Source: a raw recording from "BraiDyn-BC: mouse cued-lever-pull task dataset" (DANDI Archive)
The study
25 mice were imaged across the dorsal cortex over 15 sessions while learning to pull a lever with the right forelimb within 1 s of a tone and hold it for water. The collection relates cortex-wide activity to movement and to behavioural change during learning.

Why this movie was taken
It is one routine excerpt, not chosen for its content. Awake, head-fixed female VG1-GC#87 (VGluT1-Cre::Ai162, 99 days old), training day 6. GCaMP6s in excitatory neurons, seen through intact skull, reports population calcium, not single cells. Olfactory bulbs top, visual cortex bottom, left hemisphere left. Left panel: blue-excited fluorescence, fixed contrast. Right panel: blue minus violet dF/F, brighter = more active, against each pixel's 25th percentile in this clip, -7.4% (black) to +26.6% (white); some vessel signal remains. 199 frames, 0 to 59.4 s, about 0.3 s apart, each averaging 9 raw frames, so faster events are blurred. Tones (0.2 s): 3.9 s (successful pull, water at 4.2 s) and 16.2 s (pull too short, no water). Lever pulling recurs from 4.1 to 57.4 s, the longest listed bout 4.1-10.5 s; licking is mainly 4.0-12.8 and 44.5-51.2 s. No behaviour video is shown. Scale not recorded.

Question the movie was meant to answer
Does activity across the dorsal cortex change around tones, pulls, licking and water, and if so where and when?

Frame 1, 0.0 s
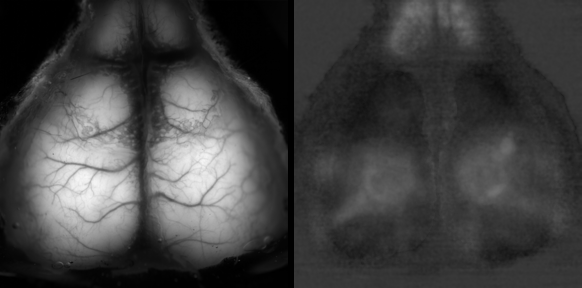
The dorsal cortex of an awake mouse lies under intact skull, with the olfactory bulbs in front, then frontal motor cortex, the somatosensory areas and, at the back, visual cortex, with retrosplenial cortex along the midline. VGluT1 excitatory neurons carry GCaMP6s, which brightens when spiking lets calcium in and dims over roughly a second, so each pixel pools many cells and their processes. In other work, sensory input reaches cortex through the thalamus, motor cortex helps drive the contralateral forelimb, callosal axons couple the hemispheres, and movement and arousal change activity widely. The experiment asks how this network responds to the tone, pull, licking and water; a right-forelimb pull should engage left sensorimotor cortex, though often both sides.

Nearly four seconds before the first tone, the cortex is already unevenly active. The olfactory bulbs are well above their baselines, perhaps with sniffing. Paired central patches, probably limb and trunk somatosensory cortex, are moderately raised, with a band reaching posterolaterally on the left and two small foci on the right, one or both possibly residual vessel signal. Frontal and visual cortex are low. The near-symmetry suggests shared spontaneous activity, but without behaviour video I cannot exclude small body movements.

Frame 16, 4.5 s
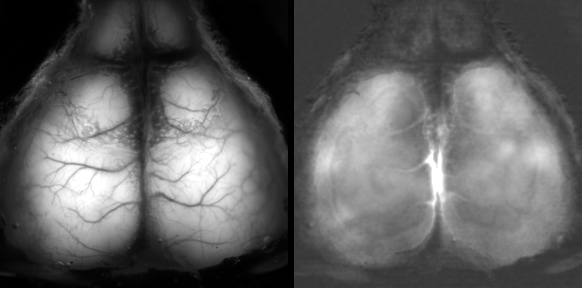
Within about half a second of the tone, the cortex moves from a low state to broad bilateral activation. At 3.6-3.9 s most of both hemispheres was below baseline; by 4.2 s, and more strongly now, frontal motor areas, lateral somatosensory cortex and, more weakly, visual cortex are all raised. Tone, licking, pull and water fall within 0.3 s, so their contributions cannot be separated. Motor commands, forelimb and mouth feedback and arousal probably combine, and the near-symmetry argues against a purely left forelimb response.

The brilliant midline and bright veins mark the sagittal sinus and its tributaries. The image hardly shifts sideways, so a change in blood volume or tissue depth as the animal moves, imperfectly corrected, is likelier than retrosplenial firing. The diffuse rise away from vessels is better evidence for calcium.

Before the tone, excitatory activity waxed and waned: frontal cortex fell far below baseline at 1.5 s, then at 2.1 s, as a first bout of licking ended, nearly all dorsal cortex rose, most in limb and whisker territories, and subsided by 3.0 s. A broad rise therefore needs no tone. A left counterpart to the right anterior focus then makes a purely vascular origin less likely. The olfactory bulbs, high earlier, have dimmed, so the surge is not brain-wide.

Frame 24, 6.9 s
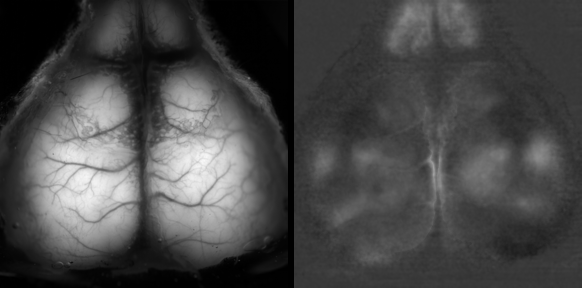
The broad surge hands over from frontal to somatosensory cortex. Frontal activity falls from 4.8 s and reaches baseline by 6.0 s, although licking and lever pulling continue, so its response probably belonged to cue, movement onset or reward arousal rather than sustained movement. The central limb and trunk patches instead keep climbing, cresting at 5.1-5.4 s at about 20% above baseline. Lateral foci (perhaps orofacial or secondary somatosensory cortex) and posterolateral bands also stay raised, then all fade, the right lateral focus lasting best. The load sensor records one of its strongest spells of body movement from 4 to 8 s, so limb and mouth feedback is a plausible drive; the similar pre-tone pattern shows that these areas are not pull-specific.

The midline vessel signal fades as the surge falls, so the earlier diffuse rise may also have contained some blood or movement contamination. Its weaker return at 6.9 s fits this.

The olfactory bulbs rebound by 5.4 s, possibly with resumed sniffing. At 6.6 s left posterior visual cortex briefly brightens; by 6.9 s it weakens and the right posterior edge dips, with no clear cause.

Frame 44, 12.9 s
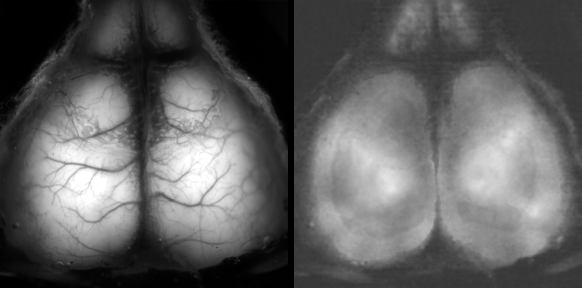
The cortex produces another broad bilateral surge without a tone or new water delivery, this time with a second bout of lever pulling. The first bout ended at 10.5 s; a new one runs from 11.8 to 12.7 s, and the cortex climbs from 12.0 s while licking continues to 12.8 s. Self-initiated forelimb movement is therefore the likeliest driver, with arousal or posture adding. At 12.9 s central somatosensory patches are strongest, with frontal, posterior and midline-flanking areas also raised. Lateral ovals, probably whisker cortex, and a band behind the patches rise less. The sinus stays dark, so this diffuse rise looks more like calcium than the vessel-marked one at 4.5 s.

Before this, activity rose and fell repeatedly within the first bout: somatosensory and left posterior cortex rose at 7.8 s, most areas sank by 9.0-9.3 s, and a weaker rise at 9.9 s included frontal cortex. Limb and trunk patches weakened last as visual cortex dropped below baseline by 11.1 s, and a right anterior focus led the recovery from 11.7 s.

The olfactory bulbs follow a partly separate course, bright at 9.0 s when cortex is low and dimmer at 9.9 s when it rises.

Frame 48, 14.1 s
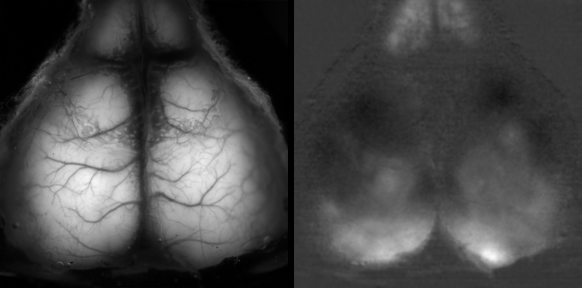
The surge peaks and then ends unevenly, handing the strongest activity from somatosensory to posterior cortex. The central limb and trunk patches crest at 13.2 s, about half a second after the pull bout ends. Posterior cortex, probably visual and posterior retrosplenial, peaks by 13.5 s as they begin to fade. Frontal and somatosensory cortex then collapse by 14.1 s, leaving bilateral posterior bands and a bright right posteromedial focus. This order could reflect spread through corticocortical connections or a separate, later thalamic drive; 0.3 s sampling cannot decide.

Given GCaMP6s's slow decay, such a rapid fall implies that excitatory firing dropped abruptly across the network. Paired lateral frontal areas sink below baseline, probably into a quiet state, although incompletely corrected blood inflow after the surge could deepen the dip. Pulling and licking have both just ended, so loss of movement-related drive is the likeliest cause. The posterior activity has no known visual trigger, and the focus's position at the tissue edge leaves some vessel contribution possible.

The olfactory bulbs stay moderately active throughout, again partly independent of cortex.

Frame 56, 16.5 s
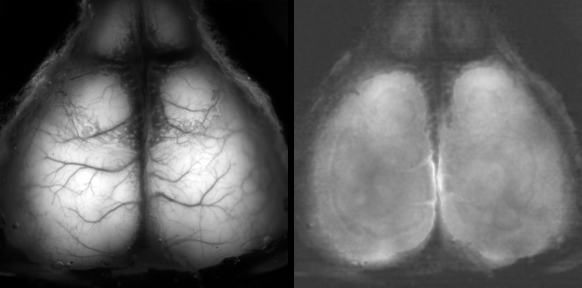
The excitatory network rebuilds from the front before the tone, and the tone and pull then extend it across the hemispheres. At 14.4-14.7 s somatosensory and lateral cortex fall deeper below baseline while both frontal poles begin to recover. Frontal activity strengthens along the midline and crests at 15.9 s, just before the tone, at nearly 20% above baseline, as posterolateral cortex briefly dips at 15.3 s. The load sensor is almost silent from 14 to 16 s, so this rise is neither evoked by the tone nor an echo of strong movement; preparation to act or anticipation is plausible.

At 16.2 s, around tone onset, frontal and lateral cortex drop back while posterior cortex holds. By 16.5 s, with licking from 16.3 s and the short pull from 16.4 s, frontal cortex recovers without passing its earlier crest and the lagging lateral somatosensory areas fill in. Sound-driven arousal and movement probably add to the ongoing rise. No water comes, so reward is not needed for a broad response.

The sinus and its tributaries brighten abruptly at this pull onset, as at 4.5 s but not 12.9 s, suggesting that movement or blood-related contamination inflates the last step.

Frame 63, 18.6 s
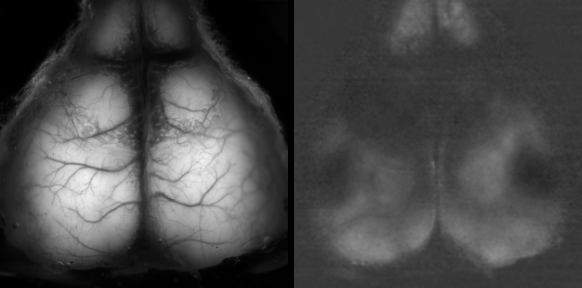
The surge with the unrewarded pull breaks up from front to back, passing through somatosensory to posterior cortex while pulling continues to 17.9 s. Frontal excitatory activity starts falling medially by 16.8 s and is near baseline by 18.3 s. Meanwhile the central limb and trunk patches stand out from 17.1 s, crest around 17.4-18.0 s and fade as the pull bout ends, leaving bilateral posterior bands, probably visual cortex, strongest among the cortical areas at 18.6 s. A similar order followed the pull bout near 12 s, so frontal cortex seems tied to starting the movement, while limb feedback probably sustains the middle step; a recurrent network sequence could give the same order.

The right patch is stronger, with an arm reaching anterolaterally, which is not what feedback from the right forelimb alone predicts; left-limb or postural movement is possible. Because the patches crest to 18.0 s without water and after lick contacts end at 17.3 s, licking is not needed to hold them.

Lateral ovals, probably whisker cortex, sink below baseline, most deeply on the right. Sinus signal peaks at 16.8 s and largely clears by 17.4 s, so contamination cannot easily explain the later patches. The olfactory bulbs brighten as frontal cortex falls.

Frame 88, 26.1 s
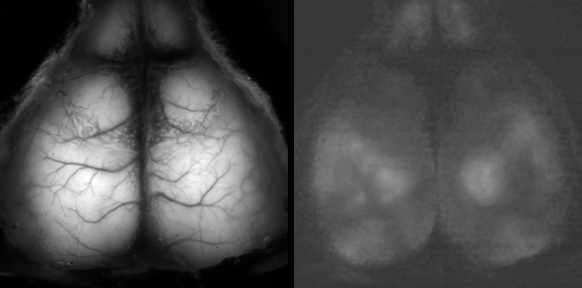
The excitatory network surges four times without a tone, each time with a listed pull. Near 19.5-19.8 s most dorsal cortex rises with a brief pull and licking. Medial frontal cortex then falls, leaving limb patches, anterolateral strips and visual cortex, and a second rise at 21.0 s accompanies the next pull. At 22.2 s anterolateral sensorimotor areas, probably forelimb and mouth, drop far below baseline on both sides, while the midline-flanking retrosplenial strips are spared. Reduced firing probably contributes, but delayed blood inflow could deepen the dip.

A stronger, nearly hemisphere-wide surge follows at 22.8-23.1 s with another brief pull, and is gone by 23.7 s, when the olfactory bulbs are bright. The sinus brightens at 19.5, 21.0 and 22.8 s, so vessel flashes mark pull onsets whether or not a tone sounds.

Frontal and lateral cortex recover by 24.9 s, before the next pull, while the limb and trunk patches and visual cortex are suppressed. Whisker-like ovals and frontal cortex are brightest at 25.2-25.5 s as pulling begins, and by 26.1 s, still within that bout, the patches are strongest and frontal activity has weakened. This handover fits preparation giving way to movement and limb feedback.

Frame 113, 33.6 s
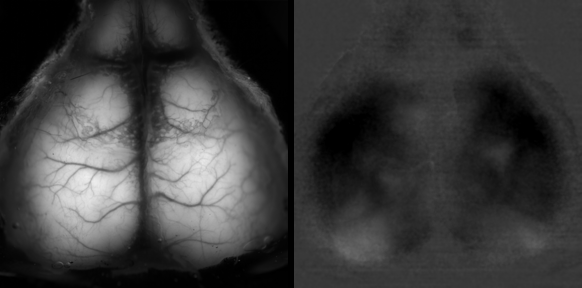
The excitatory network swings between opposed frontal and posterior states, with another cortex-wide surge between them at an uncued pull. The limb and trunk patches, raised during the pull bout that ended at 26.4 s, are still strong at 27.3 s. By 28.5 s they, visual cortex and the retrosplenial strips lie far below baseline; retrosplenial sparing at 22.2 s was therefore not a fixed feature of troughs. Frontal cortex then climbs steadily to 29.7 s while the load sensor reads almost no body movement, so it probably prepares the pull that starts at 29.8 s. In other mice, cortical activity foretells self-initiated pulls by seconds, though motor cortex there was first inhibited (PMC9671502).

By 30.0 s, as pulling and licking begin, nearly all dorsal cortex is active, strongest in right lateral cortex, probably whisker area. The diffuse rise fits calcium, though bright sinus margins suggest some contamination. By 31.2 s it has collapsed, leaving posterior and weak somatosensory activity; by 32.4 s paired frontal foci replace it. A bout from 32.5 s brings only a weak, brief broad rise at 32.7 s, so surge size does not simply follow pulling. At 33.6 s frontal and lateral territories are deeply suppressed while visual cortex, especially left, is raised.

This reversal argues against one uniform arousal signal, but reduced firing and delayed blood inflow could both deepen the troughs. The olfactory bulbs are bright at 27.3 and 31.2 s but low at 33.6 s.

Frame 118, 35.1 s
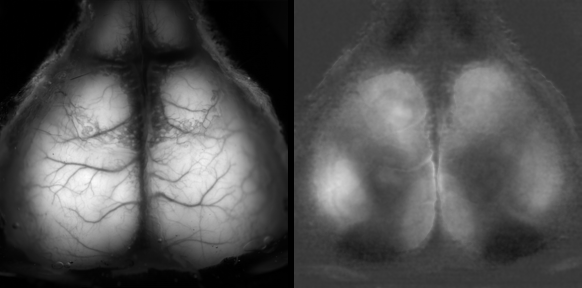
The excitatory network reverses again within 1.5 s, in two steps: a brief whisker-area rise, then a stronger surge joining frontal, whisker and midline-flanking retrosplenial cortex as the next pull begins. Midline-flanking tissue recovers first at 33.9 s, and by 34.2 s the lateral ovals, probably whisker cortex, lead a weak widespread rise while anterolateral cortex lags; no pull or lick is listed then. Most areas subside at 34.5 s, leaving those ovals and a small left focus, perhaps limb or trunk cortex.

At 34.8 s the frontal poles strengthen as visual cortex falls far below baseline. By 35.1 s, with pulling and licking just starting, whisker areas, more strongly on the left, and frontal cortex are bright together, with a left frontomedial focus. Whisker sensory cortex receives motor-cortical and thalamic input in other work, so whisking around the pull is a plausible guess, but no video confirms it. Visual cortex stays suppressed, so this is not uniform arousal.

Bright sinus margins, a left tributary and fur-edge relief accompany the pull onset and suggest that movement inflates the last step. The olfactory bulbs stay below baseline.

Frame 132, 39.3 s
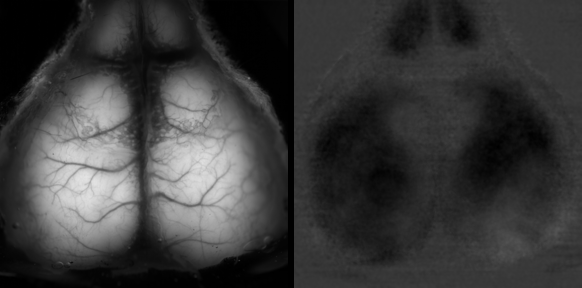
The surge spreads to all dorsal cortex during the pull bout, then retreats front to back into a deep lateral trough. By 35.7 s visual cortex and the limb and trunk patches, suppressed or weak at 35.1 s, have joined. The sinus, bright at 35.4 s, is dark again, so contamination cannot easily explain this broad state.

Pulling ends at 36.0 s, and frontal cortex is near baseline by 36.3-36.6 s, while limb and trunk patches, bands around the whisker ovals and posterior visual cortex stay raised. The patches weaken at 36.9 s and recover at 37.2-37.5 s as a new pull bout begins, so renewed drive, probably limb feedback, holds them rather than only slow GCaMP6s decay. Frontal cortex barely rises with this bout, so a pull does not always recruit it. The order resembles that seen after 13 and 16.5 s, again alongside pulling.

Between 38.7 and 39.3 s, after the bout ends, lateral sensorimotor cortex drops far below baseline on both sides, sparing medial frontal cortex and weakly active right visual cortex. Firing probably falls together across linked areas as body movement subsides, with blood volume perhaps adding. The olfactory bulbs, bright at 36.6 s, are now low with cortex.

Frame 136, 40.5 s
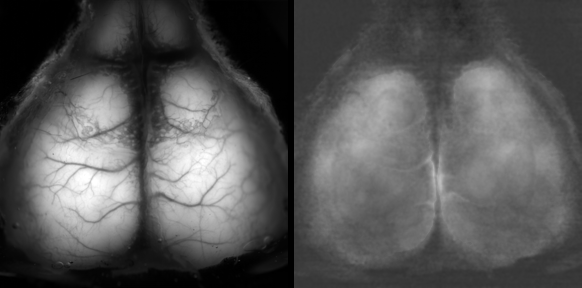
The excitatory network climbs out of its trough in stages, and lateral sensorimotor cortex, the most suppressed territory, lags. By 39.6 s medial frontal cortex, the midline-flanking strips and visual cortex have risen, while anterolateral cortex and the limb and trunk patches stay far below baseline. At 39.9 s the frontal poles and lateral ovals, probably whisker cortex and brighter on the right, join. Visual cortex then drops back by 40.2 s as frontal and whisker areas hold, so this is not one uniform arousal ramp. No pull is listed between 38.4 and 40.4 s and body movement is low, so the frontal rise precedes the next action.

This resembles the recovery at 33.9-35.1 s: midline first, then whisker and frontal cortex together while visual cortex falls, and each ends in a pull. The repeat hints at a preferred order, perhaps set by movement preparation or whisking.

At 40.5 s, as licking and a pull bout begin, the limb and trunk patches and visual cortex fill in, making activity hemisphere-wide without a tone. The sinus margins and tributaries brighten abruptly, so movement probably inflates this last step. The olfactory bulbs only return toward baseline.

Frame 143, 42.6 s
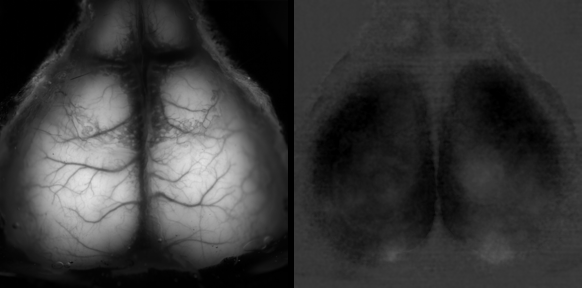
The network completes another front-to-back cycle, from cortex-wide activation to deep suppression in about 2 s, around a pull bout that runs to 41.5 s without a tone. The sinus signal has gone by 40.8 s while diffuse activity strengthens, so contamination does not explain the whole surge. The limb and trunk patches, with arms reaching anterolaterally, crest at 41.1-41.4 s, while the forelimb is still pulling, as frontal cortex falls. The lateral ovals, probably whisker cortex, also dim early, having helped lead the rise, so their excitatory drive probably ends before that of the limb territories.

By 42.0 s, just after the pulls stop, the right patch and posterior visual cortex persist best; by 42.6 s lateral sensorimotor cortex and the retrosplenial strips are far below baseline, leaving two posterior foci where an edge vessel could contribute. The repeat fits frontal drive at movement onset followed by limb feedback during it, though an intrinsic sequence is not excluded. Reduced firing and delayed blood inflow may both deepen the trough.

The olfactory bulbs brighten as frontal cortex falls, as after 16.5 s, perhaps with sniffing, then fade.

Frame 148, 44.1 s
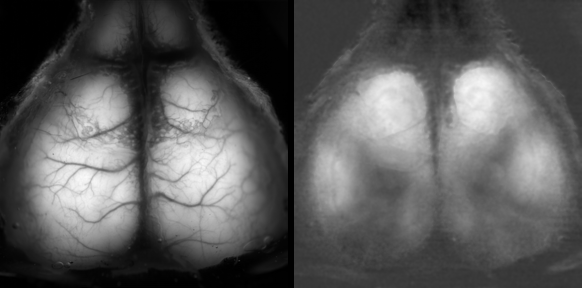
The excitatory network swings into the frontal-whisker state for a third time, about a second before the next listed licking at 44.5 s and pull at 44.6 s. After a brief return toward baseline at 42.9 s, with the right limb and trunk patch slightly ahead, anterolateral frontal cortex begins rising at 43.2 s as posterior cortex sinks again. By 43.5 s frontal and lateral areas, probably whisker cortex, are bright together on both sides while visual cortex lies far below baseline. Activity then extends back along the midline, and by 44.1 s the retrosplenial strips and, weakly, visual cortex have joined; the limb and trunk territories lag.

Here the midline strips follow rather than lead, so the midline-first order I proposed at 40.5 s is not fixed; frontal-whisker pairing is the steadier feature. The load sensor shows little body movement from 42 to 44 s, so preparation for licking or pulling, or whisking, explains the rise better than limb feedback, and the lagging limb territories fit that. The sinus stays dark, favouring calcium, although fur-edge relief suggests some movement. The olfactory bulbs fall below baseline, again opposite to frontal cortex.

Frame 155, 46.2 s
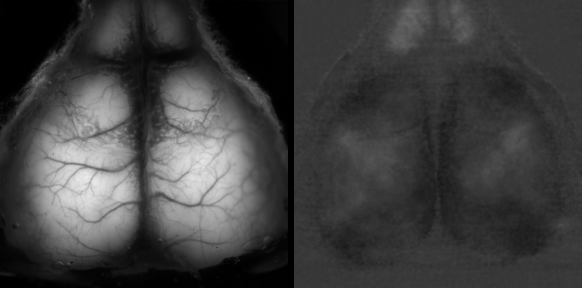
The network's frontal-whisker surge becomes cortex-wide as licking and a short pull begin, then collapses although licking is listed as continuing until 51.2 s. Frontal cortex crests at 44.4 s, about equally on both sides and at over 25% above baseline the strongest frontal activity so far; the lateral oval is stronger on the right. Because the rise began more than a second earlier, neither licking nor the pull can have started it, though preparation for them could have. By 44.7 s limb, trunk and visual cortex have filled in; the sinus and its tributaries flash in that frame only, so the first licks and the pull probably inflate this step.

At 45.0 s, as the pull ends, the sinus is dark and the limb and trunk patches emerge, the right one brighter. Frontal cortex falls steeply by 45.6 s, while these patches and their anterolateral arms persist through 45.9 s. As after 4.5 s, sustained licking does not hold frontal cortex active.

By 46.2 s frontal, midline-flanking and visual cortex lie below baseline, leaving only weak somatosensory bands. Visual cortex does not finish this cycle, so a posterior ending is not obligatory. The olfactory bulbs rise as cortex falls, perhaps with sniffing.

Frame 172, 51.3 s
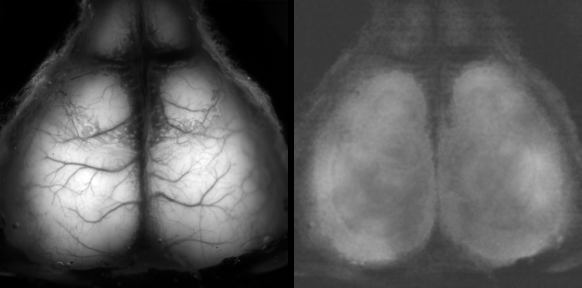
The excitatory network keeps switching states throughout the licking bout, so licking does not impose one steady pattern. Nearly all cortex sinks below baseline at 46.5-46.8 s, the deepest trough since 3.6 s, while licking goes on. At 47.1 s, with a new pull bout, frontal cortex and the lateral ovals, probably whisker cortex and stronger on the left, are raised together. By 48.0 s, still within the bout, those ovals and a frontal band are suppressed while the limb and trunk patches, mainly the right, stand out; posterior bands have joined them by 48.6 s.

After another trough at 49.2 s, frontal cortex returns at 49.5 s largely without the ovals, around a brief pull, and activity is broad but short-lived at 49.8 s. The anterior poles are still raised at 50.4 s as lateral sensorimotor cortex sinks, more deeply on the right. Frontal-whisker pairing is therefore less steady than I proposed at 44.1 s, and frontal cortex need not fall first.

At 51.3 s nearly all dorsal cortex is active, led by the right oval, as licking ends but a pull bout begins at 51.1 s. The dark sinus favours calcium, unlike at 47.1 and 49.5 s. Pulling, as in the surge at 12.9 s, is a likelier driver than the end of licking.

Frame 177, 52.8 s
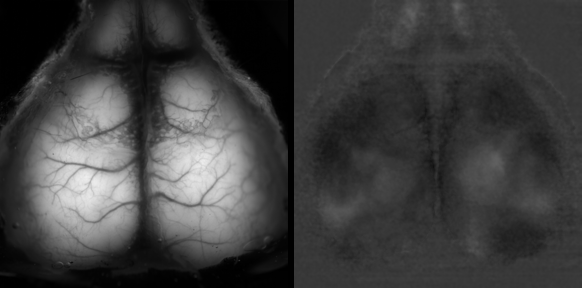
The excitatory network leaves the surge in a front-to-back order, interrupted by a second, briefer activation, then drops into a trough. Frontal cortex dims by 51.6 s, and by 51.9 s, as the pull bout ends, the limb and trunk patches, the right stronger with its anterolateral arm, stand out. At 52.2 s much of cortex rises again, most sharply in paired posterolateral foci behind the whisker ovals, perhaps higher visual or whisker-association cortex. A rise cannot come from slow GCaMP6s decay, so these areas must have received renewed drive, although no new pull is listed. With the sinus dark, calcium is the likelier source.

The foci and patches outlast the others at 52.5 s. By 52.8 s anterolateral sensorimotor cortex is below baseline on both sides, and right visual cortex is more suppressed than left, so the hemispheres are not tightly locked there. Listed licking and pulling have both ended, so the patches briefly persist without them; postural feedback remains possible. The olfactory bulbs stay only slightly raised as frontal cortex falls, so they do not always brighten then.

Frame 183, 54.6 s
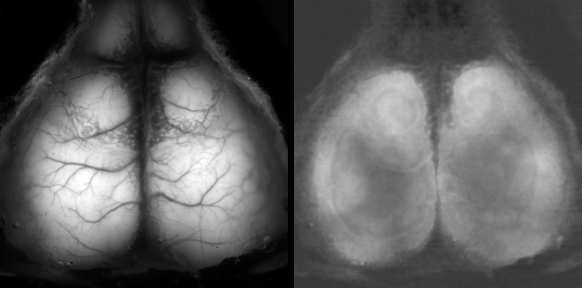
The excitatory network rebuilds from the front, passes through a brief frontal-whisker state, then recruits all dorsal cortex as licking and an uncued pull begin. Both frontal poles rise at 53.1 s while the lateral ovals, probably whisker cortex, and right visual cortex are suppressed. The ovals switch from suppressed at 53.4 s to bright at 53.7 s, more strongly on the right, then largely fade by 54.0 s as frontal activity holds. So brief a burst suggests transient whisker input or a whisk, though neither is visible.

Meanwhile the limb and trunk patches, among the last areas active in the previous surge, fall below baseline while body movement is below average. Loss of limb feedback during a pause probably reduces their firing, and delayed blood inflow could add. Frontal cortex, active more than a second before the pull, is plausibly preparing it. The retrosplenial strips join at 54.3 s; visual cortex and the ovals are strongly raised by 54.6 s, with licking from 54.5 s and pulling from 54.6 s, and the limb territories still lag. Sharp vessel and midline margins suggest movement inflates this last step. The olfactory bulbs drop as frontal cortex rises, again opposing it.

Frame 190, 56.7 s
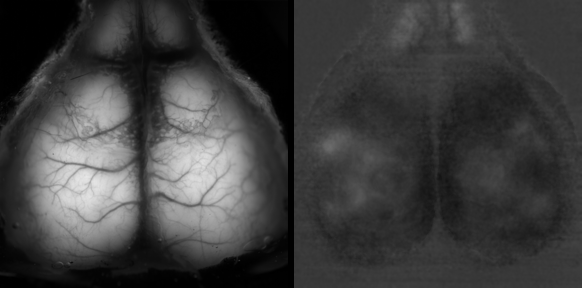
The excitatory network completes another front-to-back cycle, from cortex-wide activation to a deep trough in about 2 s, starting with the short pull that ends at 55.0 s. The lagging limb and trunk territories fill in by 54.9 s, when the sinus margins and tributaries brighten, so movement probably inflates that step. The sinus is dark again by 55.2 s, and the later pattern is better evidence for calcium.

Frontal cortex then dims while the limb and trunk patches strengthen, the right one leading with its anterolateral arm; by 55.8 s the left is broader and brighter. Right dominance is therefore not fixed. The patches outlast the listed pull by about a second, so they do not report lever pulling alone. Patches, arms and posterolateral foci surround the dim lateral ovals, as if body and face territories stay driven after whisker drive stops, perhaps by postural or limb feedback; the load sensor still reads average body movement.

Between 56.1 and 56.7 s these areas and visual cortex fall together, leaving mainly a left anterolateral focus, perhaps forelimb or mouth cortex. So fast a drop suggests that firing stops abruptly, with blood inflow possibly adding. The olfactory bulbs brighten as frontal cortex falls, then fade.

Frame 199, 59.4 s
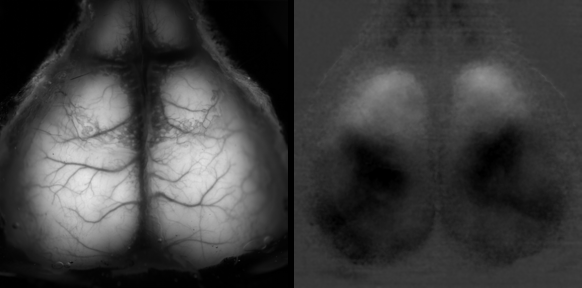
The excitatory network leaves its trough with a weak broad rise, keeps only the limb and trunk patches, then hands activity to frontal cortex, without a strong cortex-wide surge before the clip ends. At 57.0 s visual cortex sinks deepest; at 57.3 s, during the last listed pull, most of cortex except visual areas rises slightly, and by 57.6 s both patches stand alone, so limb feedback or a posture change is plausible. They persist at 58.2 s while the lateral ovals, probably whisker cortex, are suppressed. The ovals then recover as frontal cortex rises at 58.5 s, and both are bright at 58.8 s with visual cortex suppressed.

By 59.4 s only frontal cortex stays raised, while the limb territories are far below baseline and the load sensor reads little movement. This is the state that preceded several earlier pulls. The sinus is dark, favouring calcium, though blood inflow after the patches' activity may deepen the limb dip. The olfactory bulbs again fall as frontal cortex rises.

Across the clip, activity does change around both tones, but similar surges accompany most uncued pulls, so two trials cannot separate the tone from movement, licking and water.

